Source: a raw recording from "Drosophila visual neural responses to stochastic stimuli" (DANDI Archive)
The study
The authors altered ion channel expression in single cell types of the fly motion-detection circuit and imaged the direction-selective T4 (light edges) and T5 (dark edges) neurons, to ask how input timing relates to speed tuning.

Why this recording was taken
It is one of many, from a female that, going by its label (T4T5_GC6f_CacRNAi), is a genetic control: cac RNAi transgene, no target cell type. Two-photon imaging (930 nm) of the optic lobe in a living fly; T4 and T5 carry GCaMP6f, brighter as calcium rises. Left: fluorescence, fixed contrast. Right: dF/F against each pixel's 25th percentile in this clip, from -97.0% (black) to +502.9% (white), so no change is dark grey. Clip 0 to 59.69 s, 195 frames, about 0.31 s apart, each averaging 4 raw frames; only the first 780 of 12762 raw frames. Times assume 13 Hz (the series header says 3 Hz, taken as an error). Visual stimuli were used, but what was shown and when is not stored. Scale and orientation unknown. Frames appear already motion-corrected; 216 raw frames were shifted back, so black margins and jumps can occur. Horizontal stripes or uniform flicker are probably stray stimulus light. Not chosen for its content; may be uneventful.

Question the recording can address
Does fluorescence in T4 and T5 change during this minute, where and when, and what is movement or stray light?

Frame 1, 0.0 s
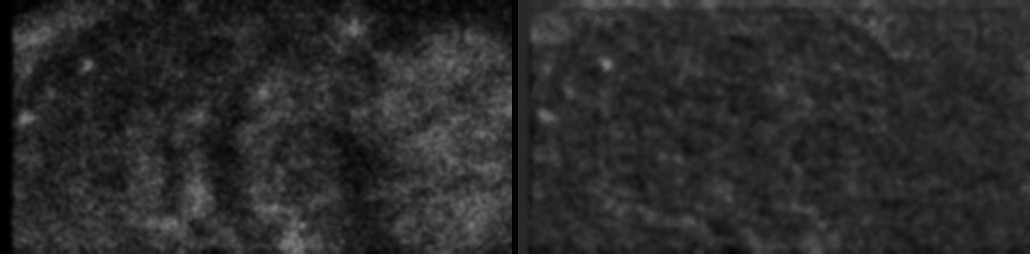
T4 and T5 are the fly's first strongly direction-selective neurons in the motion pathway. In other work, T4 dendrites in the medulla compare light-edge signals from neighbouring points in the visual field, T5 dendrites in the lobula do the same for dark edges, and both send axons to four lobula plate layers, one per preferred direction. Input delays help determine which motion a cell prefers, so the study alters channels in single cell types to shift timing. Cacophony is the pore-forming subunit of the presynaptic calcium channel that drives transmitter release. Here its RNAi transgene apparently has no target cell, so the circuit should work normally.

GCaMP6f dimly fills a broad, grainy region on one side and patchy bands separated by darker gaps on the other. These are probably neuropil packed with T4/T5 processes, but without known orientation I cannot assign them to medulla, lobula or lobula plate layers, or separate T4 from T5.

Most of this tissue sits near its own low-calcium baseline, with no band or layer standing out in dF/F. Two or three small spots at the far margin are modestly above baseline; they could be local calcium in single processes or bright structures displaced by movement. One frame cannot decide.

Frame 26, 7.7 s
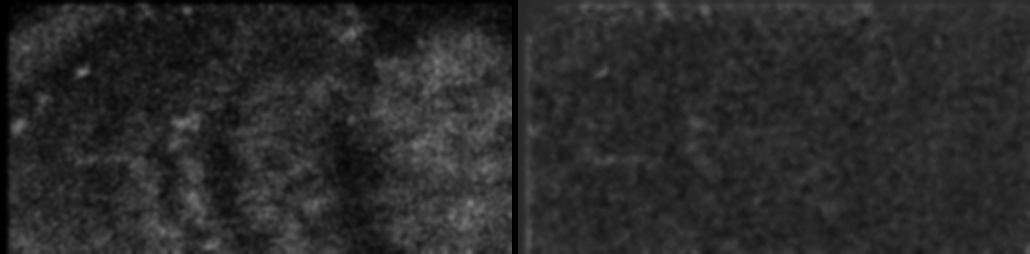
T4 and T5 show no strong local calcium response over these eight seconds, but the banded neuropil is mildly raised for the first three. From 0.3 s it brightens diffusely, with dF/F about 20–27% through 1.8 s in tissue that starts near zero, while the broad grainy neuropil barely changes. The rise persists to about 3.1 s, latterly strongest in one band, and is gone by 3.7 s. GCaMP6f could do this if a stimulus or the fly's own motion briefly drove many T4/T5 processes. The frames from 0.3 to 1.2 s needed a large alignment shift, so some brightening may be tissue moving into the focal plane. However, the bands stay raised after that shift ends, so sideways displacement alone does not explain it, though a slower focus change could.

The small marginal spots noted at the start persist in fluorescence, slightly displaced, even as their dF/F fades. This favours stable bright structures moving over local calcium events. The faint thin line across the bands at 7.7 s follows no band and is probably stray light or motion.

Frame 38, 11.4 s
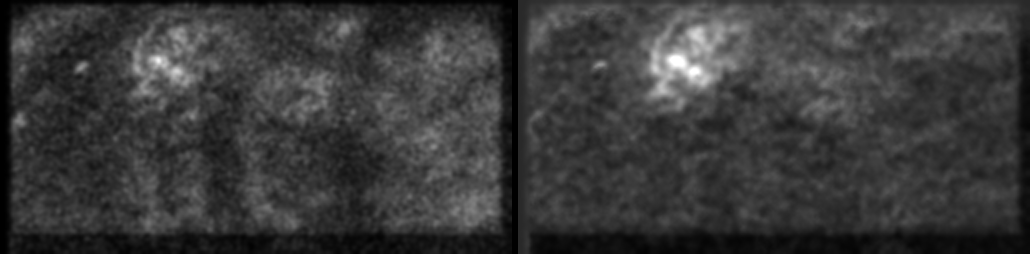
A small group of T4/T5 processes has probably just undergone a strong calcium rise, the first change here that is clearly local. From 11.1 to 11.4 s a grainy cluster appears at one end of the outer band, the one nearest the marginal spots, with two cores reaching the top of the dF/F scale where the same tissue was in view and dim at 10.8 s. A weaker patch rises in the wide band beside the broad neuropil, while the inner band lying between them does not join. Because these cells are arranged retinotopically, an edge in part of the visual field could drive such restricted patches.

A slower, tissue-wide brightening also begins at about 9.2 s. Dark gaps with little label gain about as much light as the neuropil, which neither calcium nor focus should do, so this is probably stray stimulus light from a brightening scene. It lifts dF/F everywhere by some 20–30%, far less than the local cluster.

Movement remains a rival: the alignment shift reverses direction just at this step, and band texture also changes. The marginal spot keeps its place, which weakens but does not exclude a focus change. Decay in place would favour calcium. Fainter band changes at 9.2–9.5 s accompany an earlier shift and do not last.

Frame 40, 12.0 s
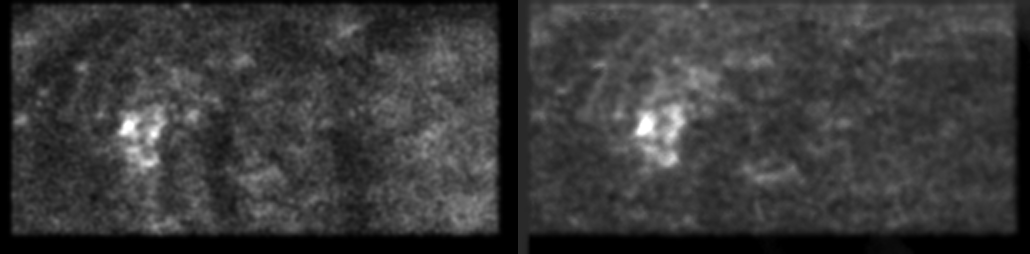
A wave of calcium is probably passing along the outer band, with neighbouring T4/T5 processes becoming active in turn. The group that was strongest at 11.4 s falls to a faint, diffuse residue by 12.0 s. Over the same time the peak shifts along the band, through an intermediate position at 11.7 s, into processes that were near baseline before. A weaker patch in the wide band beside the broad neuropil advances the same way, roughly in parallel, while the inner band and the broad grainy neuropil show no comparable response.

Because these neurons are retinotopic, an edge crossing the visual field would produce this sequence. The stray light is still climbing across the whole tissue, so a light edge filling the screen is a plausible cause. The restriction to certain bands could reflect direction preference or which processes lie in the focal plane.

The marginal spot and the dark gaps between bands hold their places, so sideways brain movement cannot explain the advance. This makes calcium more likely than at 11.4 s, though motion may still distort the fine texture, and tilting through focus is not fully excluded.

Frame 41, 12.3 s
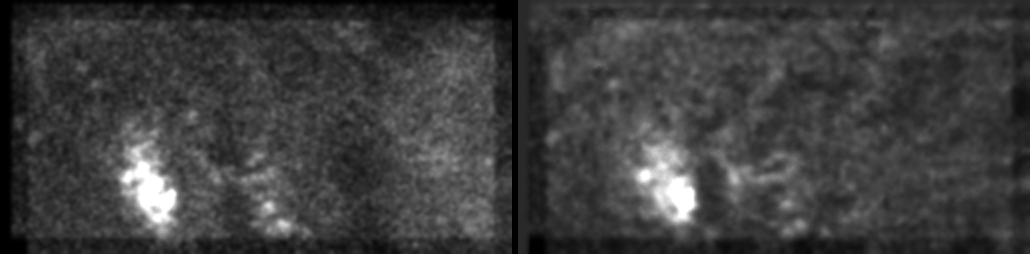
The calcium wave appears to continue along the outer band, recruiting a further group of T4/T5 processes more strongly than the last. The compact cores active at 12.0 s have fallen to a diffuse residue, while tissue farther along, near baseline 0.3 s earlier, now holds a broad cluster that reaches the top of the dF/F scale, so its true peak is unknown. This suits a moving edge driving neighbouring retinotopic columns in turn, with GCaMP6f in the earlier group decaying behind it. Stray light rises throughout the wave, as a spreading light edge would cause; in other work T4 prefers such brightness increments and T5 decrements [PMC5582866]. The larger response could mean stronger drive, more processes in focus or a lower local baseline.

Weaker, broken-up spots in the wide band also lie farther along, while the broad grainy neuropil gains only the same light as the dark gaps.

Another alignment shift falls here, and the marginal spot looks displaced or doubled, so it is a poorer reference than before. The peak advances several times farther than that spot moves, which still favours calcium, but some of the apparent decay and brightening may be motion.

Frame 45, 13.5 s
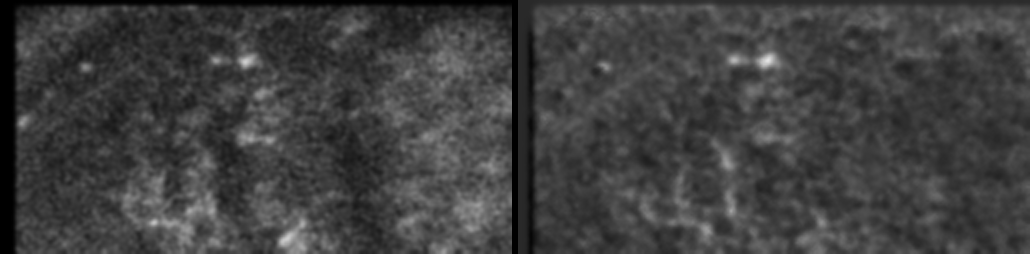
The wave of T4/T5 activity peaks and then dies away. At 12.6 s the active cluster broadens across the outer band, largely saturating the dF/F scale, after advancing only slightly. It then fades roughly in place, to a patchy remnant by 13.2 s and a faint outline by 13.5 s. The marginal spot stays almost fixed from 12.6 s, so this decay strengthens the calcium reading. It suits GCaMP6f after drive ends, although the alignment and fine texture still change. Small dark gaps within the cluster become clear as it fades, probably unlabelled tissue between T4/T5 processes.

The wide band's weaker spots mostly fade over the same time. The stray light stops climbing at about 12.6 s and stays high, so the moving edge may have finished crossing the screen as the wave ended. The broad grainy neuropil sits nearly 40% above its dF/F baseline, but the dark gaps have brightened about as much in absolute terms, so most or all of that is light rather than a response.

Two compact spots at the opposite end of the wide band stand out from 12.9 s and persist without advancing. They could be new local calcium or bright structures brought into focus.

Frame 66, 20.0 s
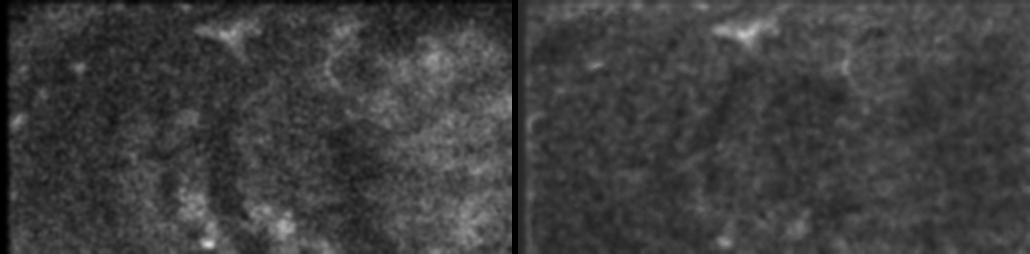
The T4/T5 activity that swept the outer band subsides, and no new wave follows in the frames seen here. The last outline of the active cluster is nearly gone by 14.8 s. The bright tissue that remains is a different structure, the end of the inner band, which did not carry the wave. It stays in place well above its baseline with irregular fluctuations, strongest at about 15–17 s, so it is probably labelled processes drifting in focus, although sustained calcium could contribute.

The whole tissue, dark gaps included, stays uniformly brighter than before the wave throughout this interval. This step resembles stray light from a screen left bright and implies no tonic T4/T5 response.

The two compact spots at the opposite end of the wide band weaken almost in place, clearly by 15.7 s, and are lost by 17.8 s. GCaMP6f usually decays within about a second, so this slow fade suggests lingering activity in a few processes or a gradual drift out of focus.

By 19.7–20.0 s a branched bright structure appears beyond those spots, with a thin curved process beside the broad neuropil. Because alignment and band texture change too, neurites moving into the focal plane are more likely than a calcium response. The rippled dF/F across the bands at 19.1 s is probably also movement.

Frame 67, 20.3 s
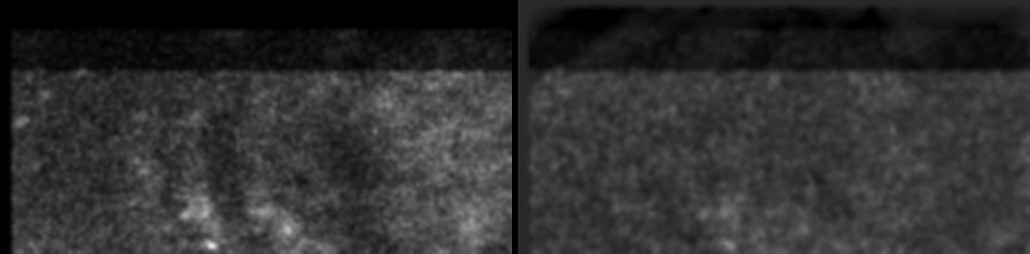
The brain has probably moved abruptly, and T4 and T5 show no convincing calcium response in this step. The dark strip along the edge is tissue missing from some or all of the averaged raw frames after a large alignment shift, so its very low dF/F does not mean calcium fell there.

The branched structure seen at 20.0 s lay mostly within that strip, so its loss alone says little. However, the thin curved process extended into tissue still in view, and it too is gone after 0.3 s. GCaMP6f would usually leave some residue that soon after a response, which supports the earlier reading that neurites briefly entered the focal plane.

The bright ends of the inner and wide bands and the marginal spot stay nearly in place, so much of the sideways movement has been corrected. The diffuse dF/F in the remaining tissue, about 35% above baseline in bands and broad neuropil alike, is no higher than just before. It is the stray light that has filled the field since the first wave, so it adds no sign of new activity.

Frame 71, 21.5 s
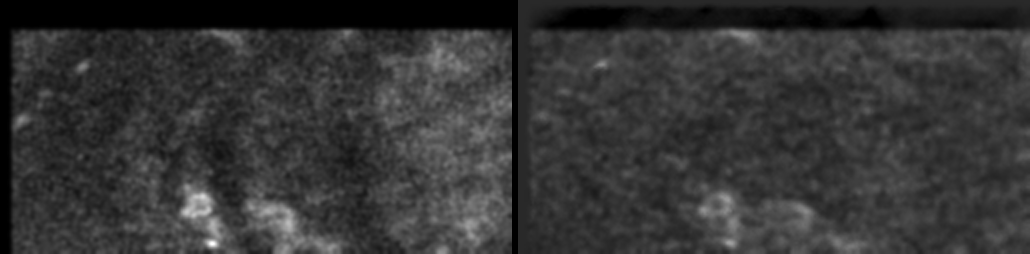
The T4/T5 processes at the bright ends of the inner and wide bands now stand somewhat further above baseline, but without an advancing wave. By 21.2 s both ends brighten, and at 21.5 s one shows a small ring around a dark centre while its neighbour shows a curved, outlined patch. The ring is already faintly visible at 20.6 s, so this is probably existing structure coming into focus, perhaps labelled processes around an unlabelled neurite or cytoplasm around a nucleus. A modest calcium rise could add to it; steady brightness once the tissue settles would favour focus.

Tissue lost at the edge returns as the alignment shift shrinks. A second marginal spot appears with it from 20.9 s and then holds its place; its earlier position lay in the missing strip, so it need not be newly active. Part of the branched structure seen at 20.0 s is also visible beside the remaining strip at 21.5 s, which suggests a persisting neurite more than a brief calcium event. The stray light across the tissue begins to fall slightly, and the broad neuropil changes only with it and in its shifting grain.

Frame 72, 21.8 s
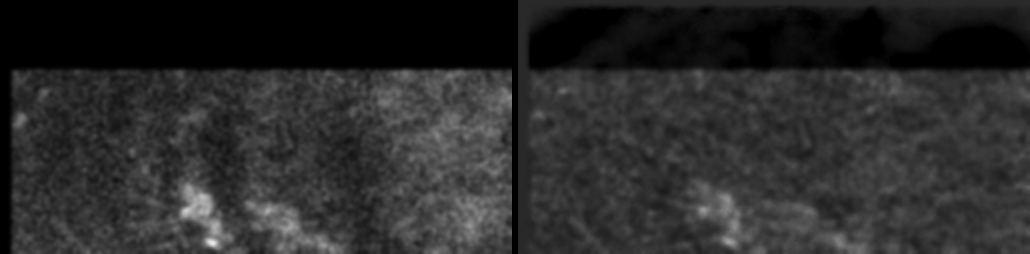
The brain has probably moved again, and T4 and T5 show no convincing new calcium response. The missing strip at the tissue edge widens within 0.3 s, so its very low dF/F again reflects absent tissue. The second marginal spot lay at or within that strip, so its disappearance says nothing about its activity, while the original marginal spot, still in view, stays nearly in place.

The T4/T5 processes at the two band ends remain modestly above baseline, but the ring breaks into an irregular patch and its neighbour loses its curved outline. Structure that changes form while its overall brightness roughly persists fits a shift in focal plane, which supports the earlier reading, although averaging misaligned raw frames could also blur it. A small sustained calcium rise is not excluded, since the tissue has not settled.

The broad neuropil's grain rearranges without overall brightening, as expected from movement and noise. No activity advances along the bands.

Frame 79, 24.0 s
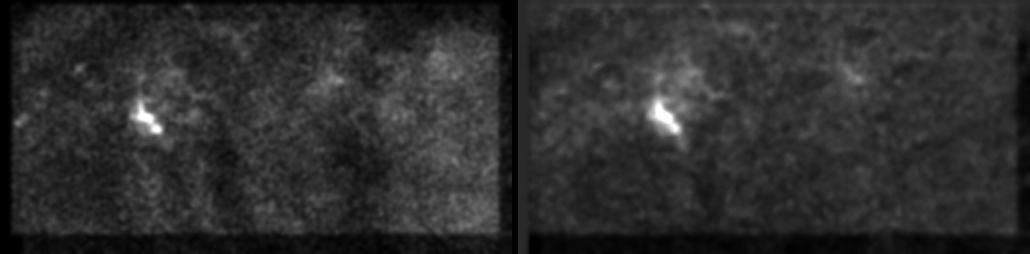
A small group of T4/T5 processes may have undergone a strong calcium rise at 24.0 s. A compact, elongated cluster reaches the top of the dF/F scale within a fainter halo, in outer-band neuropil that was in view near baseline at 23.7 s. A faint elongated spot at 23.7 s lay farther back along that band, so activity could be advancing, but two frames cannot establish another wave.

Before this, the stray light fades steadily. Gaps and neuropil alike lose most of their extra brightness between about 21.5 and 24.0 s, as if a dark edge were now covering the screen. In other work T5 signals such brightness decrements [PMC5582866], so T5 is the more likely source.

Movement is a serious rival, because the alignment shift reverses just here and the missing strip switches to the opposite edge. The marginal spot stays nearly in place, which argues against sideways displacement but not a focus change. A second patch, in the wide band beside the broad neuropil, is present from 23.4 s and fades at 24.0 s, so the two do not rise together.

The inner and wide band ends lost most of their raised dF/F by 22.8 s, more than the fading light explains, which gives a small decaying calcium rise or a focus change some weight.

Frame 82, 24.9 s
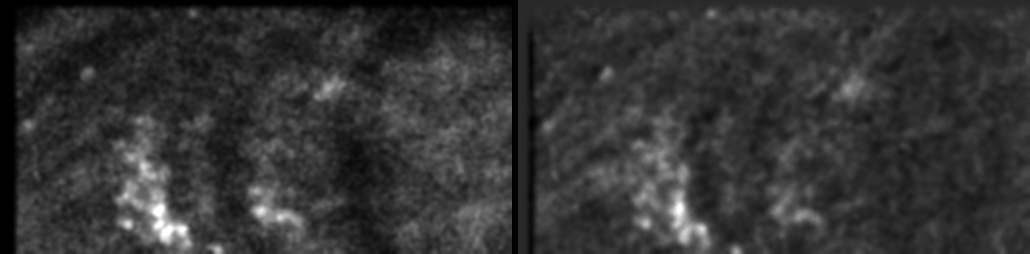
A second calcium wave is probably passing along the outer band, as suspected at 24.0 s, and in the same direction as the first. The compact T4/T5 group active then falls to a patchy residue by 24.3 s. The strongest activity next appears farther along the same band at 24.6 s and near the field edge at 24.9 s, in tissue that was in view and dim earlier. The wide band beside the broad neuropil joins later and more weakly, with patches clear by 24.6 s, while the inner band between them is again largely spared. As with the first wave, an edge crossing successive retinotopic receptive fields would explain this order, while GCaMP6f decays behind the front. Stray light nears its low level as the wave runs, so this edge was probably dark where the first was light. T4 and T5 cells preferring one direction share a lobula plate layer in other work [PMC5582866], which would explain why the same band carries both.

The alignment shift changes sharply at 24.6 s, but the marginal spots move far less than the peak, arguing against sideways displacement. Focus change and blurring still complicate the dimming at 24.3 s. The patch beside the broad neuropil brightens again but stays put, more like structure entering focus. The broad neuropil shows no comparable response.

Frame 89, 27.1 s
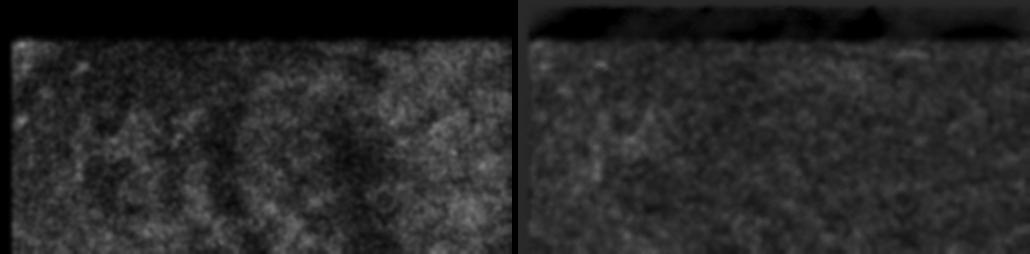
The second calcium wave dies away, returning the T4/T5 processes close to baseline without recruiting a further group in view. The strong cluster at the field-edge end of the outer band dims by 25.2 s and breaks up by 25.5 s, while the wide band's weaker peak moves slightly farther toward the field's edge before fading. The front may have passed beyond the imaged region, leaving GCaMP6f to decay, as after the first wave. The marginal spots barely move, arguing against sideways displacement. The stray light also settles at the low level seen before the first wave, so the darkening has apparently ended too.

At 25.8 s small patches at similar positions in both bands stand out briefly, then weaken by 26.5 s. They could be residual activity or a focus change, which the changing texture and a diffuse rise near the margin also suggest.

By 26.5–27.1 s the bright band ends largely vanish without strongly negative dF/F, as expected if calcium, and not dense label, had made them bright. The new dark strip at 27.1 s is missing tissue. The broad neuropil shows no comparable response.

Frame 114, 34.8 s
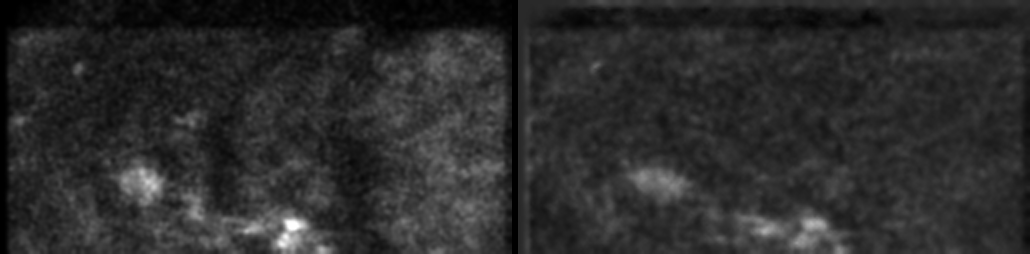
The T4/T5 processes in two bands brighten again, but stay in place rather than passing activity along the bands. Through 30.8 s the banded neuropil is mostly near baseline. By 32.3 s a rounded patch emerges in the outer band and a smaller one at the field-edge end of the wide band, which takes on fine, fibre-like processes. The inner-band end that was bright earlier is not involved. Both patches strengthen unevenly: they surge at 33.5–33.8 s, dip together at 34.2 s and surge again at 34.5 s, when the edge cluster reaches the top of the dF/F scale, while the marginal spot barely moves. A shared dip without advance could come from brain movement through focus, but so large a rise over dim tissue also suits repeated or sustained calcium. The stray light stays low until the last frame, so stray light did not make the patches. The broader dF/F at 34.8 s may be added calcium or motion blur, as another shift occurs there.

A patch beside the broad neuropil appears at 29.5 s and fades by 30.8 s, probably a focus change. The broad neuropil shows no clear response.

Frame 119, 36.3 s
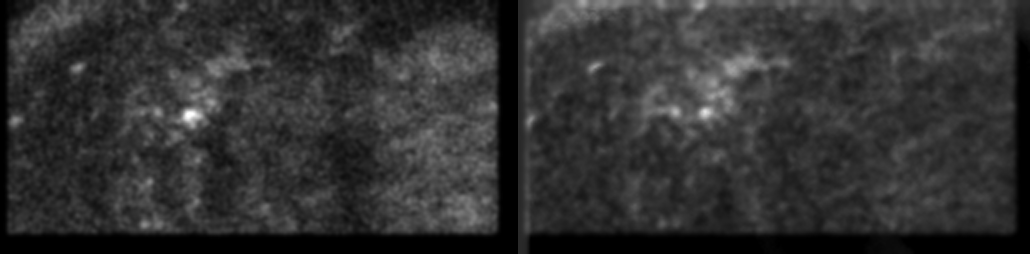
A third wave of calcium is probably passing through the T4/T5 processes, this time along the inner band and away from the field edge that the second wave approached. A compact inner-band group beside the rounded patch lights up at 35.1 s, grows into a cluster of bright cores by 35.4 s, and hands the peak to processes farther along at 35.7 and 36.0 s. By 36.3 s it dims and fragments while a weaker strand reaches farther out. The path behind it darkens within about a second, as GCaMP6f decay would allow. The inner band was largely spared by the first two waves, so a reversed edge may be exciting cells with the opposite preference; in other work each of the four lobula plate layers serves one direction, with up and down in adjacent layers [PMC5582866]. The stray light rises from about 34.8 s across the whole tissue, so this is probably a light edge, as in the first wave.

The alignment shift reverses during this passage, yet the marginal spot moves far less than the peak. Changing focus may still shape the branching texture and the diffuse rise near the margin. The wide band's weaker patch fades by 35.7 s without clearly advancing. The edge cluster also fades quickly, so its rise by 34.8 s may partly have been the wave's start. The broad neuropil shows no comparable response.

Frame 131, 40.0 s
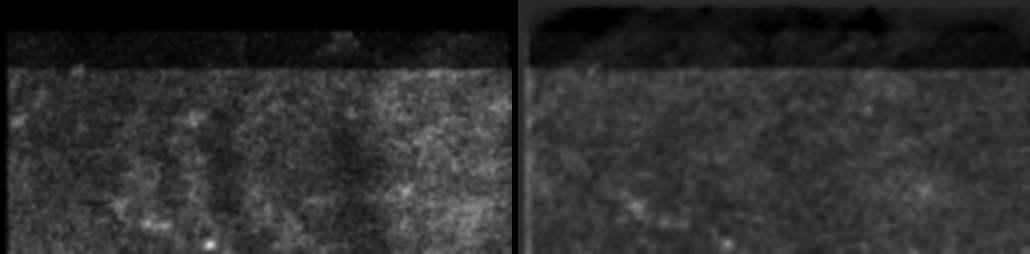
The third wave of T4/T5 activity dies out within about half a second. By 36.6–36.9 s the bright cores in the inner band are gone, leaving only a diffuse patch farther along the same path. The front may have reached processes near the opposite field edge, but the alignment shift changes here, and by 37.2 s part of that tissue is missing.

The stray light keeps climbing until about 37.5–38 s and then stays high, lifting dF/F by about 25–30% in bands and broad neuropil alike. A light edge finishing its sweep would give both the wave's end and this lasting step, which is not tonic T4/T5 activity.

No further wave follows. From 37.2 s the T4/T5 processes at the outer band's end stand out as a curved patch, which was not evident at 36.9 s. It keeps its place, with fluctuating brightness, through 39.4 s. Persistence this long without advance, beginning as the shift reverses, suggests labelled structure brought into focus, though sustained calcium could contribute. Its dF/F drops at 40.0 s as the missing strip widens, so blurring across the averaged raw frames may explain part of the fading.

Between 38.8 and 40.0 s the broad neuropil holds a weak, stationary patch, too faint to separate from focus change.

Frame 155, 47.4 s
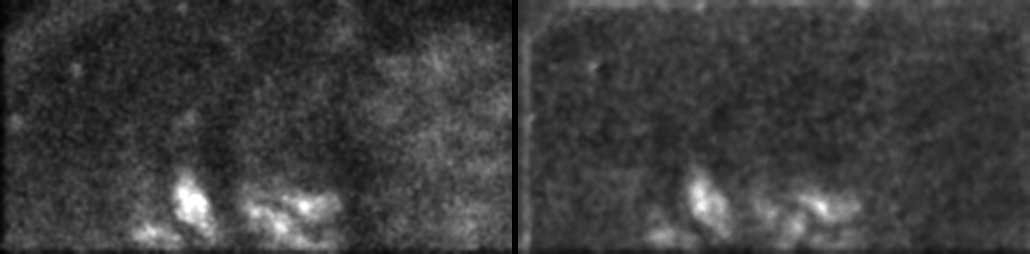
T4/T5 processes have probably just undergone a strong calcium rise at the field edge, after about six quiet seconds in which the stray light stayed high. The wide band beside the broad neuropil starts first: a compact group at its end is faint at 46.5 s and strong at 46.8–47.1 s. The inner band is only weakly raised at 47.1 s and bright at 47.4 s, with a weaker patch farther out, when the two respond about equally. This order suits a stimulus entering this part of the visual field and reaching the receptive fields of the two groups in turn. The same corner of the wide band brightened just before the third wave, which favours calcium there over a chance focus change.

The marginal spot barely moves, arguing against sideways displacement. Focus change remains possible, because a missing strip appears at 46.8–47.1 s. The broad neuropil dims slightly.

Between 42.5 and 44.9 s the inner and wide band ends brighten only mildly, with a curved outline and little dF/F, then fade; this resembles labelled structure drifting through focus. At 45.2 s a branched structure returns where one stood at 20.0 s and fades by 46.2 s. Its recurrence in the same form suggests one neurite re-entering the focal plane, though a repeated response is possible.

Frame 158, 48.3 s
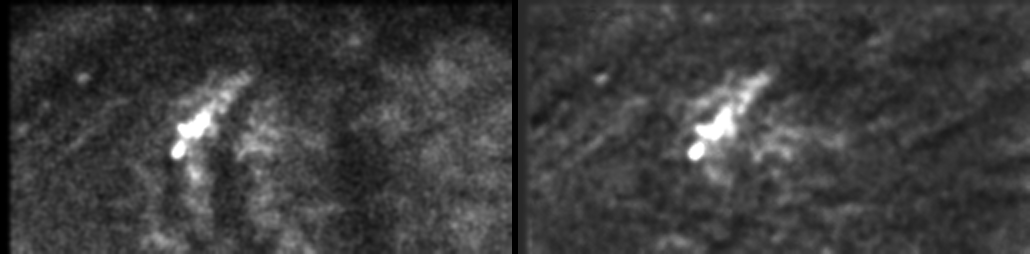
A fourth calcium wave is probably travelling along the inner band, away from the field edge as the third did. The group active at 47.4 s weakens slightly by 47.7 s. By 48.0 s three compact cores saturate the dF/F scale farther along the same band. At 48.3 s the rear core has fallen to a residue and the middle one holds its place, while activity around the front one spreads into an oblique strand of processes that were near baseline. An edge crossing successive receptive fields would produce this staggered rise and decay. T4/T5 cells of the inner band therefore respond to this direction twice, while the outer band, which carried the first two waves, now rises only weakly near the field edge.

The wide band advances roughly in parallel, but its response is now clearly weaker, so the near-equal strength at 47.4–47.7 s did not last. The marginal spot drifts far less than the front, and slightly the opposite way.

Oblique ripples across the dF/F at 48.3 s suggest movement, which may stretch the strand, although the marginal spot stays compact. The broad neuropil shows no comparable response.

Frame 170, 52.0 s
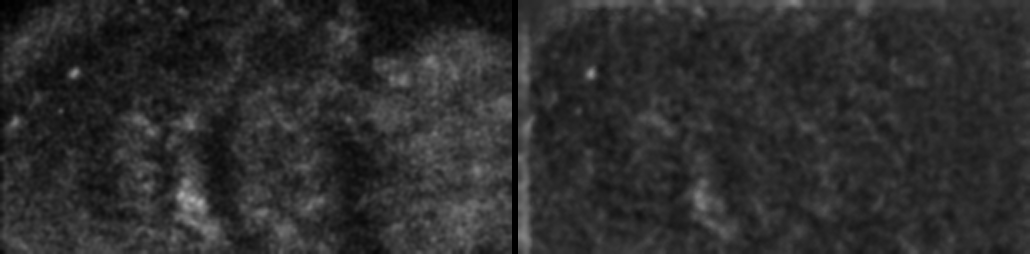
The fourth calcium wave runs to the far end of its band and then dies away. T4/T5 processes along the oblique strand still saturate dF/F at 48.6 s; by 48.9 s they have fallen to a weaker trail, with the strongest activity farther along. At 49.2–49.5 s the peak has passed a bend into a row of compact spots near the opposite field edge. The strand keeps its course through these frames, so movement probably did not create it. The wide band's weaker patch also lies farther along and fades. By 50.8 s little remains, as expected from GCaMP6f decay once the stimulus leaves these receptive fields.

The stray light falls over the same seconds, from about 48 to 51 s, and dF/F in the broad neuropil drops from about 25% to near zero. A dark edge closing over the screen would explain both this and the wave, which makes T5 the likelier source, as in the second wave. Part of the dimming between waves is therefore light, not calcium.

The ends of the inner and wide bands then brighten modestly at 50.8 s. The wide one fades, while the inner one stays in place, showing a small ring at 51.4 s like that at 21.5 s. This again favours labelled structure entering focus, without excluding weak calcium. The broad neuropil shows no comparable response.

